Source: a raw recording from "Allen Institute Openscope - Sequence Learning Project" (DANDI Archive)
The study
Head-fixed mice on a running wheel passively watch three 2 s natural movie clips (A, B, C) while two-photon imaging covers four visual cortical areas at two depths each, to ask whether neurons come to predict a learned sequence.

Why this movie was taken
One of many recordings made before, during and after sequence training; not chosen for its content and possibly uneventful. Awake male mouse, 100 days old, Cux2-CreERT2;Camk2a-tTA;Ai93: GCaMP6f in upper-layer excitatory neurons, brighter when a cell fires. Anteromedial visual cortex (AM), 263 µm deep, 51 min into a training session, in the random-order block after 500 A-B-C repeats; no earlier training on record. Left: fluorescence, fixed contrast. Right: same field as dF/F against each pixel's clip median, black 0% to white +26%, more smoothed. Flickering speckle is noise. 142 frames over 59.26 s, about 0.42 s apart, each averaging 4 raw frames; 1.19 µm per pixel. Motion-corrected by the authors; no bleaching correction stated. Running speed 0 throughout. Back-to-back 2 s stimuli, onsets (s): A 12.8, 18.8, 28.8, 30.8, 40.8, 42.8, 50.8; B 10.8, 36.8, 44.8, 52.8, 56.8; C 0.8, 6.8, 8.8, 22.8, 24.8, 34.8, 48.8, 54.8, 58.8; grey at other times.

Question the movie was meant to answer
Does fluorescence in this field change over the minute, where, and does any change relate to the clips or grey screen?

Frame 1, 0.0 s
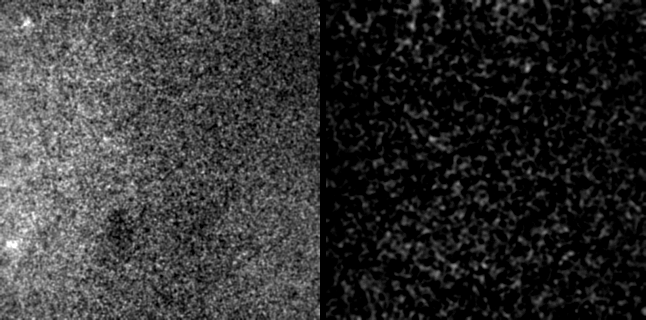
The excitatory neurons here sit in the upper layers of AM, a higher visual area that receives input from primary visual cortex and other cortical areas. Cux2 neurons occupy layers 2/3 and 4 (PMC5604087), so at 263 µm these are probably deep layer 2/3 or layer 4 cells. When such a neuron fires, voltage-gated calcium channels open, calcium binds GCaMP6f, and the cell brightens within a fraction of a second, then fades over roughly a second after a strong burst. Single spikes are mostly lost in noise at this scale: in the same mouse line, population imaging misses most one- and two-spike events (PMC8060029). The clips now come in random order after 500 A-B-C repeats, so a network that had learned the sequence might respond differently when an expected clip fails to appear; one minute of one field can only hint at that.

At this moment the mouse is stationary and facing grey, 0.8 s before clip C. The population looks quiet: dF/F shows only fine, scattered speckle, with no soma-sized patch standing out. Resting fluorescence is a diffuse haze, probably unresolved neurites and out-of-focus cells, stronger toward one side. A few compact bright spots could be labelled cell bodies or processes with high baseline calcium or indicator, and the dark patch is perhaps a blood vessel, which excludes GCaMP. Neither baseline brightness nor the gradient by itself indicates firing.

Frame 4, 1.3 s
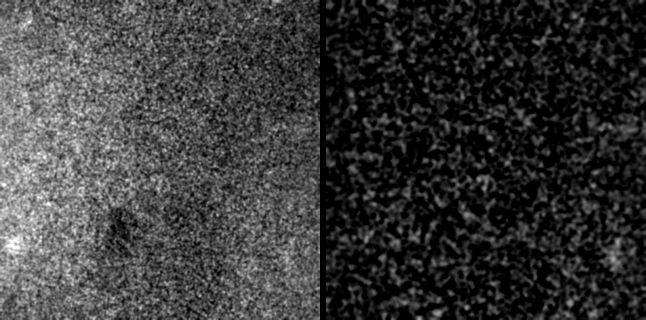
Clip C came on at 0.8 s, and about half a second later the tissue may be responding. At 1.3 s fluorescence is about 2% higher than before across the whole field, and one diffuse patch stands out on the dimmer side, far from the bright baseline spots. That patch was absent in the preceding frames. Its blurred outline is broader than a sharply focused cell body, so if real it is probably a neuron above or below the focal plane, or a cluster of dendrites and axons, where calcium is entering during firing, but it barely exceeds the noise. A fainter patch nearby, seen at 0.8 s and again at 1.3 s, is too close to the speckle to call.

The timing would suit a visual response to the end of grey, with weak input spread across the neuropil. In primary visual cortex, neuropil responds to visual stimuli more reliably than neighbouring cell bodies do (PMC5519560). A single frame after a single onset cannot separate that from spontaneous activity. A strong burst in the patch should outlast this frame; one or two spikes might not.

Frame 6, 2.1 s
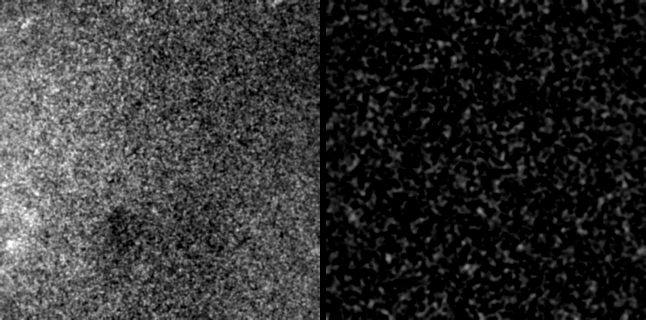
AM's diffuse calcium rise lasts only two frames of clip C: it holds at 1.7 s, has collapsed by 2.1 s, 1.3 s after onset, and the clip is still playing. Weak input to axons and dendrites at the start of the clip could rise and ebb like this, because GCaMP6f loses much of a small signal within one or two 0.42 s frames. The tissue stays in place to within a micrometre, so sideways movement does not explain the change, although a very small focus shift could go unseen.

The diffuse patch from 1.3 s is already lost by 1.7 s, while the field as a whole is still bright. It is therefore unconfirmed: a spike or two in an out-of-focus neuron, or noise. At 1.7 s a small ring appears elsewhere on the dimmer side. Cytoplasmic GCaMP around a dark nucleus would look like this in a firing cell body, but speckle can also join into arcs, and the ring is absent one frame later.

Sparse firing is common in upper-layer excitatory cells, so the lack of a clear active cell body does not mean the clip went unprocessed.

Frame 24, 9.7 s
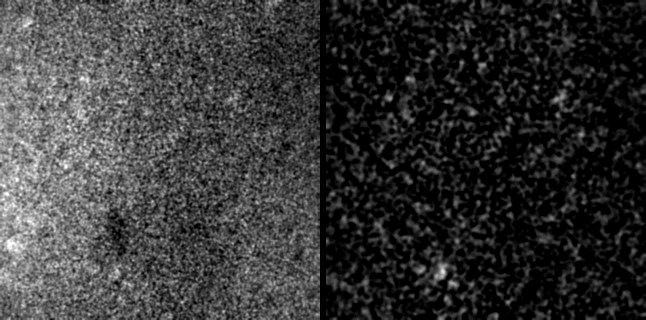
A mid-field cell or process fires during clip C, the first convincing calcium transient so far. It starts to brighten at 7.6 s, 0.8 s into the clip, peaks at 8.0 s in both fluorescence and dF/F, stays clear at 8.4 and 8.8 s, and leaves a faint remnant at 9.7 s. This quick rise and slower fade in one place is what GCaMP6f does after a short burst. The same site showed nothing comparable during the first C.

Grey had been quiet: dF/F is mostly speckle and falls to its lowest at 6.3 to 6.7 s. After C returns at 6.8 s the neuropil brightens diffusely at 7.1 s and peaks at 7.6 s, more on the brighter side, as weak visual input spread over many axons and dendrites could do. An oblique streak near the field edge, visible from 7.6 to 8.8 s, may be an active dendrite or axon.

At 9.7 s, 0.9 s into the second C, a roughly soma-sized patch brightens beside the dark presumed vessel, with a fainter patch on the dimmer side. Each could be a firing neuron, but one frame cannot confirm it. Different cells active at different moments would suit sparse clip-driven firing, and spontaneous firing equally well.

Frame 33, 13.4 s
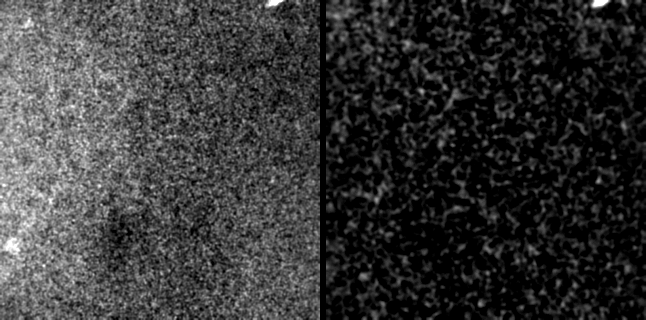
One excitatory neuron at the edge of the field fires strongly. At 12.6 s it is no more than a faint spot at the border. By 13.0 s, about 0.2 s after clip A began, it is already very bright, and at 13.4 s it is the brightest object in fluorescence and fills the top of the dF/F scale, a rise of at least 26%. A burst of several spikes, letting in enough calcium to load GCaMP6f heavily, would do this. The surrounding tissue stays in place to about a pixel, too little to carry a cell of this size across the border, so sideways movement is an unlikely cause. A movement in depth is harder to exclude for a cell cut off by the edge.

The rise falls in the frame just after A's onset, so a visual response would have to be very prompt. A also replaced the C that training had taught to follow B, but one event cannot separate preference for A, surprise or spontaneous firing. dF/F also lifts across the field at 13.0 s.

Most of the field is quiet through clip B. The patch beside the vessel has largely gone by 10.1 s, but the fainter one seen at 9.7 s on the dimmer side brightens again at the same site at 11.3 s, 0.5 s into B, which makes a real, repeatedly active cell more likely there.

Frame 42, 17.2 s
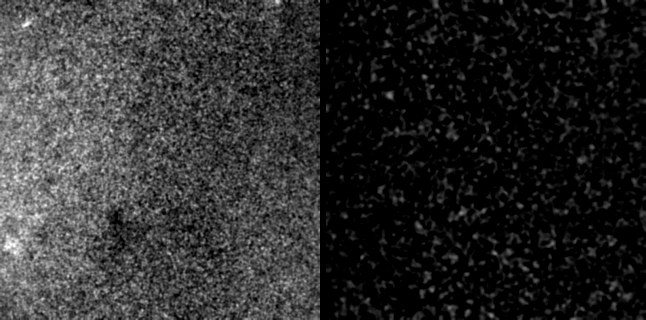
The edge neuron clears its calcium quickly: its signal is far down at 13.9 s and gone by 14.3 s, while clip A is still playing, so GCaMP6f dimmed within about 0.85 s. That is fast, but possible after a short burst. The neighbouring tissue holds its place within about a pixel as the cell brightens and fades, so sideways movement does not explain the surge; a movement in depth remains possible. The cell brightens weakly again at 14.7 to 15.6 s, peaking at 15.1 s.

Clip A ended at 14.8 s. At 15.1 s dF/F rises by about 2% across the whole field, the largest diffuse rise so far, but it has fallen back by 16.0 s. A brief neuropil response to grey, shared spontaneous input or a small change in screen light could do this.

At 16.4 s, well into grey, a soma-sized patch brightens on the dimmer side in both fluorescence and dF/F while the rest of the field is dim. It was faint at 16.0 s and has faded by 16.8 s, so it could be a neuron firing a few spikes without any clip on the screen. By 17.2 s the population looks quiet.

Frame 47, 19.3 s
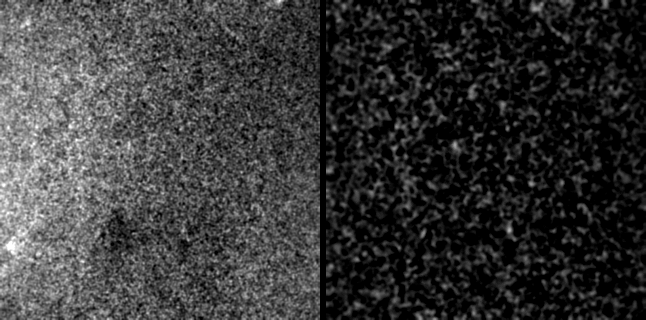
AM may be giving a weak, spread-out response to the return of clip A at 18.8 s. At 19.3 s dF/F has risen over much of the field, more on the side with higher resting fluorescence, as the combined calcium signal of many axons and dendrites would if visual input arrived. The haze resembles the one just after C returned at 6.8 s, also following grey. However, dF/F had already lifted by 18.5 s, before the clip, so at least part of the rise is spontaneous neuropil activity or another field-wide change unrelated to A.

No cell body fires convincingly: a compact mid-field spot at 19.3 s appears in one frame only and barely exceeds the speckle. The edge neuron is slightly brighter at the border but nowhere near its 13.4 s level. That cell was already bright 0.2 s into the earlier A, so its failure to surge by 0.5 s here weakens the idea of a repeatable response. The preceding grey remained quiet.

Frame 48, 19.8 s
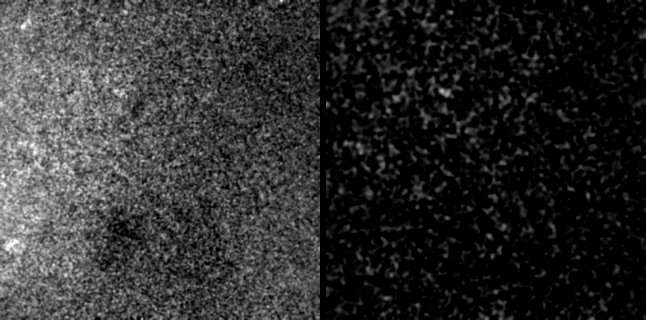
AM has not sustained the weak, spread-out rise seen as clip A returned: by 19.8 s, 1.0 s into the clip, dF/F has fallen over most of the field while A is still playing, most clearly in the half containing the presumed vessel. A brief onset input to axons and dendrites could fade this way, and so could a spontaneous fluctuation that happened to straddle the onset.

The edge neuron shows no repeat of its 13.4 s brightening, although it was bright through the same delays after A's onset last time. The tissue has not moved appreciably, so the same part of the cell should still be in view. That weakens the case for a reliable response to A.

The mid-field spot from 19.3 s has gone, so it was probably noise. A different compact patch is now brighter in both views, perhaps a cell or process with a small calcium rise, but one frame cannot establish firing.

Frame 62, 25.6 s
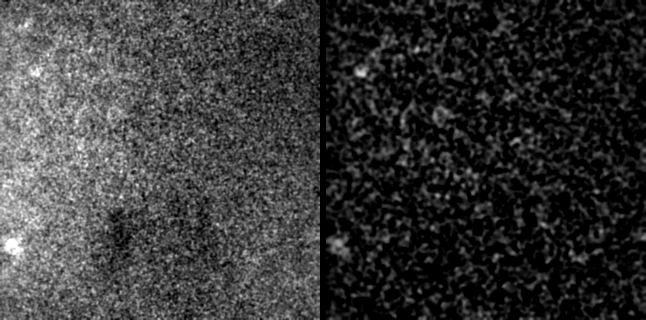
The edge neuron surges again at 22.7 s, at the end of grey and about as clip C begins, stays bright at 23.1 s and is almost gone by 23.5 s while C plays. The first frame straddles C's onset, when visual input would have had little time to reach AM, and A is not on the screen, so this surge weakens any link between the cell and clip A. The neighbouring tissue does not shift by more than about a pixel, so a second spontaneous burst fits better than sideways movement carrying a bright cell across the border.

At 23.1 s, 0.3 s into C, a clear ring brightens in both fluorescence and dF/F below the presumed vessel, as calcium-loaded cytoplasm around a dark nucleus would look. It is strong but lasts one frame, so it is probably a neuron firing briefly.

At 25.6 s, 0.8 s into the second C, a compact cell or process brightens in both views while dF/F rises across the field. A faint mid-field ring in the same frame is too weak to call. The cell beside the presumed vessel that brightened 0.9 s into an earlier C does not reappear here, so a reliable response to C remains unproven.

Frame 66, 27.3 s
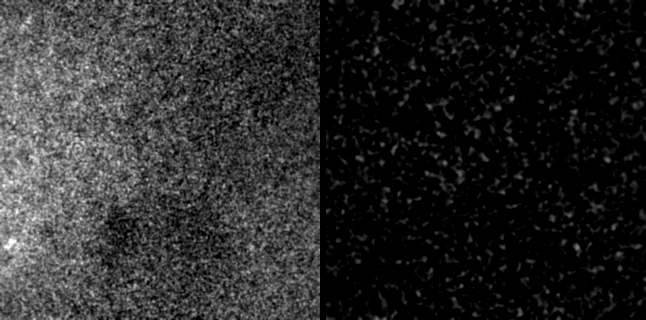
Two or more excitatory neurons in AM are firing during the later part of clip C, the clearest joint activity so far. The compact cell from 25.6 s stays bright through 26.9 s, and at 26.5 s it looks like a ring with one bright side, as calcium-loaded cytoplasm around a nucleus would. A second cell, on the dimmer side, is bright from 26.1 to 26.9 s. Both hold their places for several frames and stand above their own surroundings whatever the field-wide level, so repeated spikes replenishing calcium fit better than noise or refocusing. The mid-field ring lasted one frame and was probably noise.

Two further patches brighten at 26.9 s, just after C has ended, one of them faintly visible beforehand. By 27.3 s, 0.5 s into grey, the two sustained cells have faded, and only one of the later patches leaves a weak remnant, to 27.7 s. dF/F also drops sharply across the field at 27.3 s. Losing visual drive could quiet the cells and the neuropil together. The tissue stays in place as this happens, so sideways movement is not the cause, although so abrupt a fall leaves a brief movement in depth possible. Clip C's role remains unproven.

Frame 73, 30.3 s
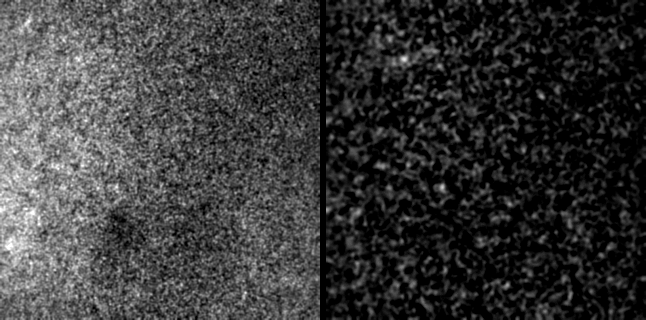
AM stays quiet through grey and the first second of clip A, then calcium may rise across much of the neuropil on the brighter side late in the clip. From 28.2 to 29.8 s, no soma-sized patch holds its place, so the cells active late in C have not visibly resumed firing, either in grey or as A begins at 28.8 s. At 29.4 s, 0.6 s into A, there is neither a clear field-wide haze nor an edge-neuron surge. This further weakens the idea of a reliable response to A's onset.

At 30.3 s, 1.5 s into A, dF/F rises broadly, more than twice as much on the brighter side, with one compact spot standing out in that haze and a second one near the presumed vessel. Both have counterparts in fluorescence, so they could be firing cells or active processes within a more active local network. The bright baseline spots look no different from usual beyond noise, so nothing points to refocusing. One frame cannot separate late clip-driven input from spontaneous activity.

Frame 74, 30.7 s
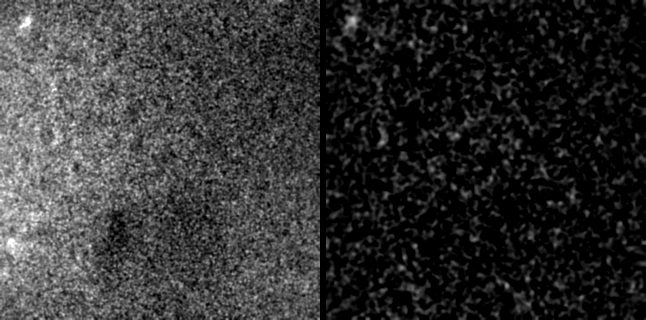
The broad calcium rise late in clip A does not last: by 30.7 s, 1.9 s into A and just before it repeats, dF/F has dropped across the brighter side and both compact spots from 30.3 s are gone. Input to the neuropil could have ebbed and GCaMP6f dimmed this fast after a few spikes.

As the haze falls, the bright spot near the corner brightens well above its usual level and gives the strongest dF/F patch in the field. The spot keeps its size, and the other bright spot on that side does not change with it, as would be expected if the whole plane had come into focus. A labelled cell or process there probably fired a few spikes, although one frame leaves this tentative. A faint crescent elsewhere on that side could be part of a cytoplasmic ring, though it barely exceeds the speckle. No clip-linked response is established.

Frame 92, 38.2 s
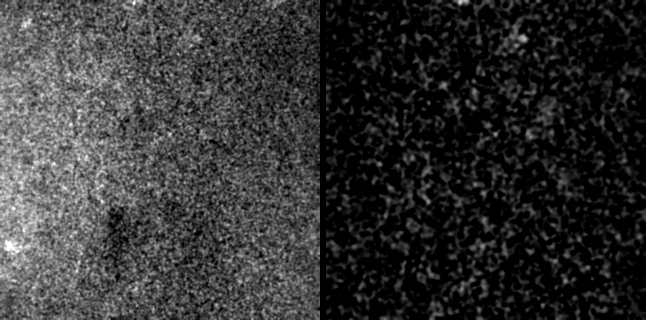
AM looks mostly quiet through the rest of clip A, grey and clip C, then shows scattered candidate activity late in clip B. By 31.9 s the corner spot's dF/F patch has gone, while a compact patch on the dimmer side brightens in both fluorescence and dF/F. It may be a firing cell, but it has faded by 33.2 s, 0.4 s into grey, when dF/F is low everywhere. dF/F lifts briefly at 34.9 s, just as C begins and too early to be driven by it, then sinks to its lowest level so far at 36.1 to 36.6 s, late in C. The two cells active late in the previous C do not reappear in any frame of this one, which weakens the idea of a reliable C response.

At 38.2 s, 1.4 s into B, dF/F has recovered broadly. A small cluster with a fluorescence counterpart stands out, as does a softer patch that could be an out-of-focus neuron. Another bright structure is cut off by the border. Sparse firing within more active neuropil would fit. The 37.0 s frame, only 0.2 s into B, was still quiet, leaving any link to B unproven.

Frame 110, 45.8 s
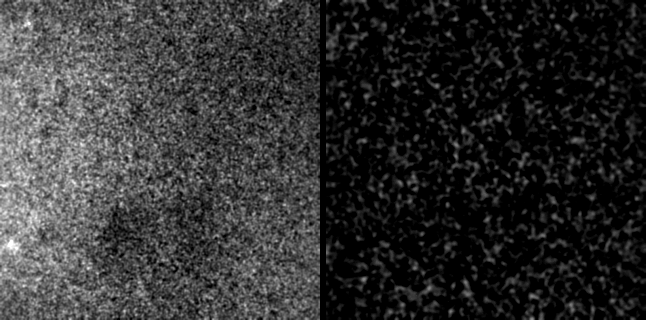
AM neuropil appears to rise and fall without following the clips. dF/F is highest 0.7 s into grey, at 39.5 s, falls by 42.0 s in the first A, lifts again late in the second A, peaks at 45.0 s as B begins, and is back to its middle level 1.0 s into B. Shared spontaneous input to axons and dendrites could do this: in primary visual cortex, stimulus-independent neuropil fluctuations are coherent over at least 200 µm (PMC5519560). The tissue does not shift with these swings, and the bright baseline spots change shape no more than noise allows.

The small cluster from late B is still bright at 38.7 s and fades as grey begins, which makes a real transient more likely there. The soft patch lingers faintly at 39.5 s and is faintly back at 44.6 s in nearly the same place; it may be an out-of-focus neuron, although it brightens only when the whole field does. At 40.8 to 41.2 s a compact patch brightens weakly at the site of the soma-sized patch seen in grey at 16.4 s. Such a recurrence suits a real cell firing sparsely, and A was only just starting, so it argues against drive by a clip. No edge-neuron surge accompanies either A, further weakening that link.

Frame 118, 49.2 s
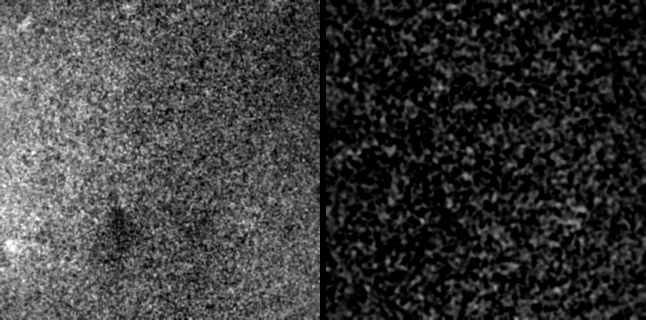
A single neuron or active process fires around the switch from clip B to grey, and the surrounding tissue then quiets. The candidate is absent at 46.2 s, faint at 46.7 s as B ends, bright in both fluorescence and dF/F at 47.1 s, 0.3 s into grey, fading in the same place at 47.5 s and gone by 47.9 s. This rise and fade over three frames fits calcium entry and clearance after a few spikes, and the field-wide dF/F level does not rise with it. Because the rise seems to begin before grey could act, late B or spontaneous firing is likelier than a response to grey. Another patch on the dimmer side brightens in both views at 46.2 s, but is gone by 46.7 s.

dF/F is lowest near 47.5 s, has lifted by 48.8 s as C begins, and is higher 0.4 s into C, mostly on the dimmer side. Diffuse rises just after the clips that began at 6.8 and 18.8 s also followed grey, so weak onset input to neuropil is possible. However, they favoured the other side, and part of this rise preceded any visual input. The tissue moves less than a micrometre, so a sideways shift does not explain it.

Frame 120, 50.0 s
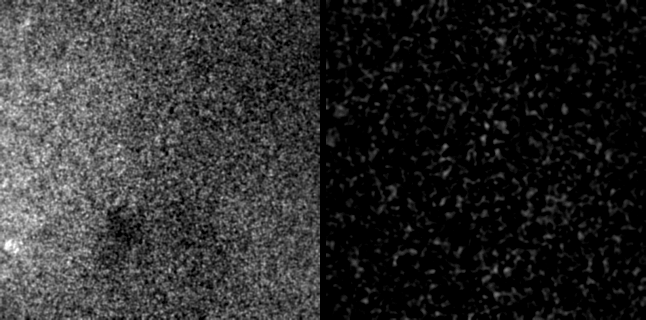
AM does not hold its diffuse rise as clip C continues: dF/F slips by 49.6 s and is low across the whole field by 50.0 s, 1.2 s into the clip. If the haze reflected weak input to axons and dendrites as grey ended, that input was brief, like the two-frame rise early in the first C. The bright baseline spots keep their size and brightness within noise through the fall, so nothing points to a focus change.

No neuron fires convincingly. A small pair of patches on the dimmer side at 49.2 s and faint oblique streaks near the border at 49.6 s each last one frame and do not rise above the noise. The two cells that were bright 0.8 to 2.1 s after the onset of the C at 24.8 s are not evident here; the first was already bright at 0.8 s then, so its absence through 1.2 s counts against a reliable response, while the second, which brightened at 1.3 s, could still follow.

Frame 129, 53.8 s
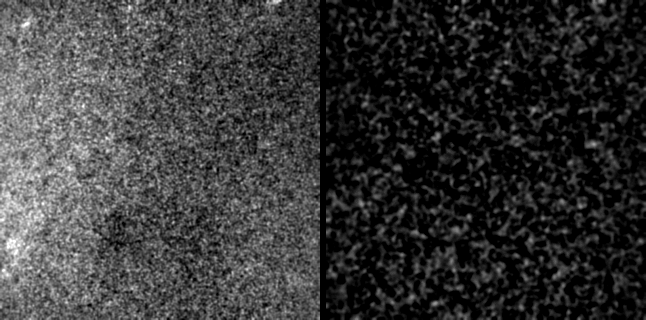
AM neuropil may be rising broadly midway through clip B, but no neuron clearly fires with it. dF/F bottoms out at 50.4 s, late in C, recovers modestly during A by 52.1 s, sags as B begins, then lifts across the field from 53.4 s to a peak at 53.8 s, 1.0 s into B. Shared input to axons and dendrites could do this. The contrast of the dark presumed vessel and the shape of the bright spots stay within their usual noise, so refocusing has no positive support. The preceding B had dF/F falling to its middle level at the same delay, which argues against a reliable B response.

By chance, A and B have followed C in the trained order, yet a single pass cannot show that expectation altered activity. The edge neuron does not surge 0.5 s into A, further weakening that link; it brightens weakly at 53.8 s along with the field, far below its two earlier surges. A pair of spots at 52.5 s and an arc at 53.0 s each last one frame and are probably noise.

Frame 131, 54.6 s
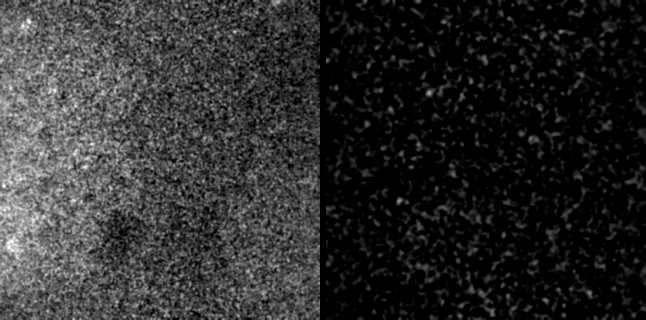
AM does not sustain the broad calcium rise seen midway through clip B: dF/F slips at 54.2 s and is low across the field by 54.6 s, while B is still playing and 0.2 s before C. Input to axons and dendrites could have ebbed, with GCaMP6f dimming over these two frames. The vessel's contrast and the bright spots' shapes vary only within noise as the level falls, so there is no sign that the plane moved in depth, although a very small shift would not be detected.

The broad rise at 38.2 s came 1.4 s into an earlier B, but at the same delay here, 54.2 s, the signal is already declining and the cluster active then does not clearly return. That weakens a reliable late-B response. No local patch holds above the noise at 53.8 or 54.2 s apart from the edge neuron's weak brightening, which has faded by 54.2 s. The small spots at 54.6 s are probably speckle.

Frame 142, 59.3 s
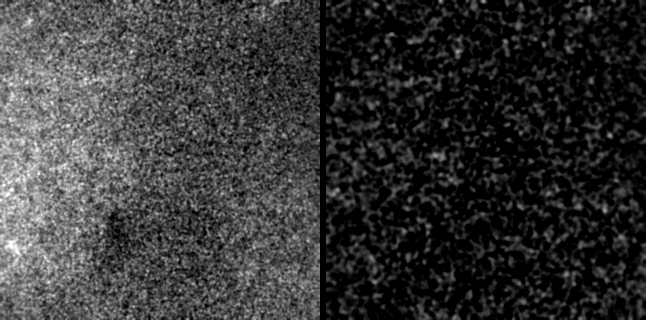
AM neuropil rises weakly early in clip C once more, but no neuron clearly fires with it. dF/F lifts across the field to 55.5 s, 0.7 s into C, falls through late C and into B, recovers in part late in B, and is higher again 0.5 s into the next C, mainly on the brighter side. Both C presentations followed B, so early-C hazes do not depend on grey ending. Taken with earlier C clips, most of which also had a brief rise 0.4 to 0.8 s after onset, shared clip-driven input to axons and dendrites is plausible. Against it, the rises differ in location, others occurred outside early C, and the last had begun before C. The bright baseline spots show no change beyond noise, so refocusing lacks support.

The two cells bright late in an earlier C do not reappear in any frame of the C from 54.8 to 56.8 s, which argues against a reliable response. After A-B-C happened to run in trained order, B replaced the expected A without a visible surge. Over the minute, sparse transient activity is clear; clip selectivity of single cells and prediction remain unproven.

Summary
Upper-layer excitatory neurons in AM integrate input from primary visual cortex and other areas. When they fire, calcium enters through voltage-gated channels and binds GCaMP6f, which brightens and then dims as calcium is cleared. In this stationary mouse most of the field stayed quiet, with sparse transients. The clearest were a neuron cut off by the field edge, bright at 13.0 to 13.4 s and again at 22.7 to 23.1 s; a mid-field cell or process that peaked at 8.0 s and was still bright at 8.8 s; two cells active together late in C (25.6 to 26.9 s), faded by 27.3 s; and one at 46.7 to 47.5 s. A ring-shaped cell brightened for one frame at 23.1 s. Diffuse signal, probably from axons, dendrites and out-of-focus cells, rose and fell by about 2% every few seconds: it was low at 20.6, 27.3, 36.6 and 50.4 s, and high at 1.3, 15.1, 26.1, 39.5 and 49.2 s. The tissue stayed in place within about a micrometre, and its fine structure looked the same when the signal was high and low, so movement and refocusing have little support, although a very small shift in depth could be missed.

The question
The movie answers this partly. Fluorescence does change, locally in a few cells and broadly across the field, without a steady decline. The single cells are not reliably tied to a clip or grey: the edge neuron fired once in seven A clips, then again as C began; the mid-field cell fired in one C; and the late-C cells did not reappear in the three later complete C clips. The diffuse signal has one tentative link. It rose by about 1% on average 0.4 to 0.8 s after C began, clearly in six of eight complete C clips and after either grey or another clip, while A and grey gave no average change and B about half as much. Shuffled stimulus labels gave as large a C average about 2% of the time, before allowing for testing four stimuli. The increase was larger where resting fluorescence was higher, which uniform stray screen light would not produce. Equally large rises came at other times, including in grey. Prediction cannot be tested with so few presentations.

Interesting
First, a weak early-C neuropil response may sit on top of larger spontaneous swings. A similar early-C rise appears in this mouse's AM two days later, but other recordings favoured other clips, so my confidence in selectivity for C is low. Averaging all C onsets in the full session against shuffled onsets would test it.

Second, two neurons were active together late in C and faded near its end. They could share input from a feature in the clip, or belong to a spontaneous ensemble. I am fairly confident they fired, and have little confidence in the clip link. Extracting both cells across every C repeat would test it.

Third, the diffuse signal fluctuates over seconds although the mouse never runs. Arousal or shared synaptic input probably drives it; in primary visual cortex neuropil fluctuates coherently over at least 200 µm without a stimulus cause (PMC5519560). My confidence in a neural cause is moderate, because small changes in depth or laser power are not fully excluded. Comparing it with pupil size, face video and the other planes recorded at the same time would separate these.

